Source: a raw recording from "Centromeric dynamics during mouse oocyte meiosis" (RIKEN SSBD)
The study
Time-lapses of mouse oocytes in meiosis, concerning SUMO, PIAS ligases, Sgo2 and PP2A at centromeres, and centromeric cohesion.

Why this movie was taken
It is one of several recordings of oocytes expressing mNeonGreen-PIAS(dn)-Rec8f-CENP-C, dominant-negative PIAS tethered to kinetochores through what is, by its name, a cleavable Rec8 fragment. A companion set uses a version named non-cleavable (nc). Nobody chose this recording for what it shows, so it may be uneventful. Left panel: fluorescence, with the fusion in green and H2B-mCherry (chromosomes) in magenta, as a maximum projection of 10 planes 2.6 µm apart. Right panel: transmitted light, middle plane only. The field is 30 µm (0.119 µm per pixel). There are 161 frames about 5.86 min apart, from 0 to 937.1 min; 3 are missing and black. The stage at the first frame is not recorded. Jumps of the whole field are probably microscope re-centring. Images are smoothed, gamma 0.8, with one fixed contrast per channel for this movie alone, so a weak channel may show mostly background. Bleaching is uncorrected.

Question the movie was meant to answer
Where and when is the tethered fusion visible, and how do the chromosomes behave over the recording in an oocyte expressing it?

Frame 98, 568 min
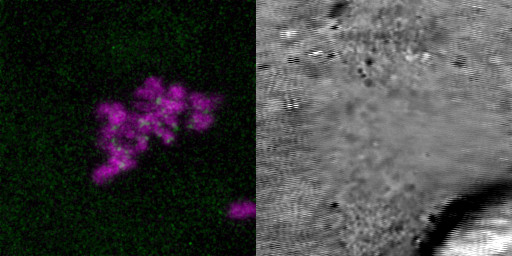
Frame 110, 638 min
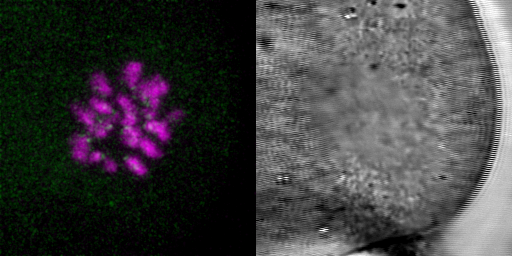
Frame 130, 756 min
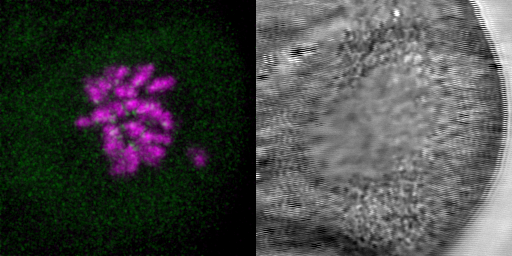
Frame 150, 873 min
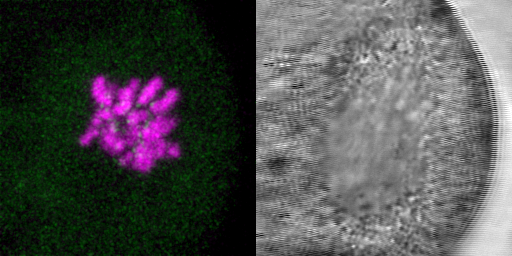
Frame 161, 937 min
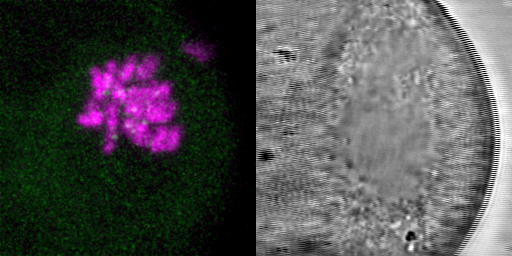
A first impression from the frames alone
Small chromatin bodies, up to two or three at once, repeatedly stray from the meiosis II group. The frames show small bodies standing clear or projecting at about 679, 720, 732, 750 (three), 756, 773, 802, 838, 855 and 884-902 min. Isolated ones carry roughly half the H2B-mCherry of an average body in the group (earlier note). Stable sister pairs with good centromeric cohesion should biorient and stay. Single chromatids cannot biorient and would wander, so local failure of centromeric protection on one or a few chromosomes is possible and is the outcome this construct was built to test. Small, poorly attached sister pairs would look the same. Two other oocytes with this fusion showed far fewer outliers, so a feature of this particular oocyte is equally possible.

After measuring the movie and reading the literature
Half-size chromatin bodies stray from meiosis II plate
In one mouse egg, small pieces with about half a chromosome's signal repeatedly stand clear of the meiosis II group (23 of 52 frames), and they may be single sister chromatids, but the recording cannot show that directly.

The tests that would settle this cannot be run here: centromeres per stray body, DNA in three dimensions, and oocytes without the fusion. What follows concerns one oocyte.

At meiosis II each of 20 chromosomes is a pair of sister chromatids joined near the centromere, which lets it be held from both poles. A lone chromatid cannot be, and would wander. The first reader saw small bodies leaving the group and asked whether they were lone chromatids.

The bodies are real. One of less than 0.6 of the mean H2B is detached in 23 of 52 frames, at 1 um or more in 10, and up to 4.2 um away. The count is 17-33 of 52 as the threshold is varied, and 0 of 61 in L48, an oocyte with the same fusion.

They are small by the same code that finds whole pairs in L48: 24 of 27 are below 0.6 here against 0 of 12 there. Restricting to sharp bodies gives 9 of 12 against 0 of 11. Three or four small bodies occur together in frames 113, 118, 120, 126 and 127, though I placed those by eye and only frame 126 has two fully detached. Only chromosome 19 should make a pair this small (established knowledge).

The projection could mislead. Signal correlates with peak brightness (0.64), and most strays are dimmer than the group. In a simulation of intact pairs, planes 2.6 um apart produce three or more apparent half-size bodies in 2.9% of frames if the axial blur is 2.5 um, but in 75-97% if it is 1.0-1.5 um. L48's few small bodies (0.5 per frame against 4.5 at matched area) speak for the broad blur. The blur itself is unknown.

Repeats are mixed. L44 has as many small bodies in the group (4.9 per frame) but detached ones in only 5 of 36 frames. Non-cleavable L13 has them in 28 of 64 frames, but its three sharp bodies are not below 0.6. L55 and nc L10 are not comparable.

Single chromatids remain the best reading, at about 55%. That the PIAS mutant caused them is untested, and the split was not seen. Normal eggs also have excursions in early meiosis II.

The source is inferred to be Ding et al. 2018, cited for the PIAS and SUMO requirement after anaphase I; it could not be read. Live conversion to single chromatids is already published for REC8 cleavage. What is left is one more probable case, of modest interest.

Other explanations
1. Intact dyads that look small because of plane spacing or end-on orientation (0.2). For: simulation at blur 1.0-1.5 um, brightness correlation 0.64, dim strays. Against: L48 under the same spacing 0 of 12; sharp strays are still half-size, 9 of 12; MI components 2 of 278 below 0.6, though bivalents are larger.

2. Small intact dyads, poorly attached (0.15). Explains one recurrent body (chromosome 19), and only 1 of 52 frames has two detached. Against: the three or four small bodies in frames 113, 118, 120, 126, 127, hand-placed.

3. Extra or broken chromatin, such as anaphase I laggards or polar-body chromosomes that rejoined (0.1). Two bodies trail at frame 81 and bodies move at the right edge in frames 100-105; not tracked to the strays.

Cause, if chromatids: residual PIAS mutant, spontaneous separation, injection or light. Cannot be separated without controls. L48, with the same fusion, has none (0 of 61 frames).

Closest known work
Nearest opened: PMC8629431 (passages): live H2B-mCherry movies of bivalents or univalents becoming single chromatids after meiosis I. Same outcome, live; caused by REC8 cleavage, complete rather than one or two chromosomes, except one or two univalents per Mlh1-/- oocyte.

PMC12436617 (passages): single chromatids in spreads when separase inhibition is lost; cites Ding 2018. Different perturbation, fixed.

PMC5612927 (passages): Mps1 inhibition, part of the sisters single in meiosis II (31% of oocytes with fewer than 20%). Same partial loss, fixed.

PMC6680117 (passages): normal meiosis II tracking; excursions up to 15 um in prometaphase II, slower in metaphase II. Baseline from another laboratory.

PMC5454377 (abstract only): premature separation with age.

Left as new: only that possible partial separation is seen live in 1 oocyte with a cleavable PIAS(dn) tether.

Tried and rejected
Counting sister centromeres by green spots: no valid positive control. Absolute body counts: vary with smoothing; the contrast with L48 was rechecked at matched area and holds. DNA-length argument alone: the projection simulation shows it is not decisive if axial blur is 1.5 um or less. My earlier statement that several strays are as bright as the group was too broad: most hand-placed ones are dimmer. L55 and nc L10 as replicates. nc L13 as a live splitting: dyad-size stray in frames 78-82, two half-size bodies on opposite sides at 102, but frames 83-101 do not connect them.

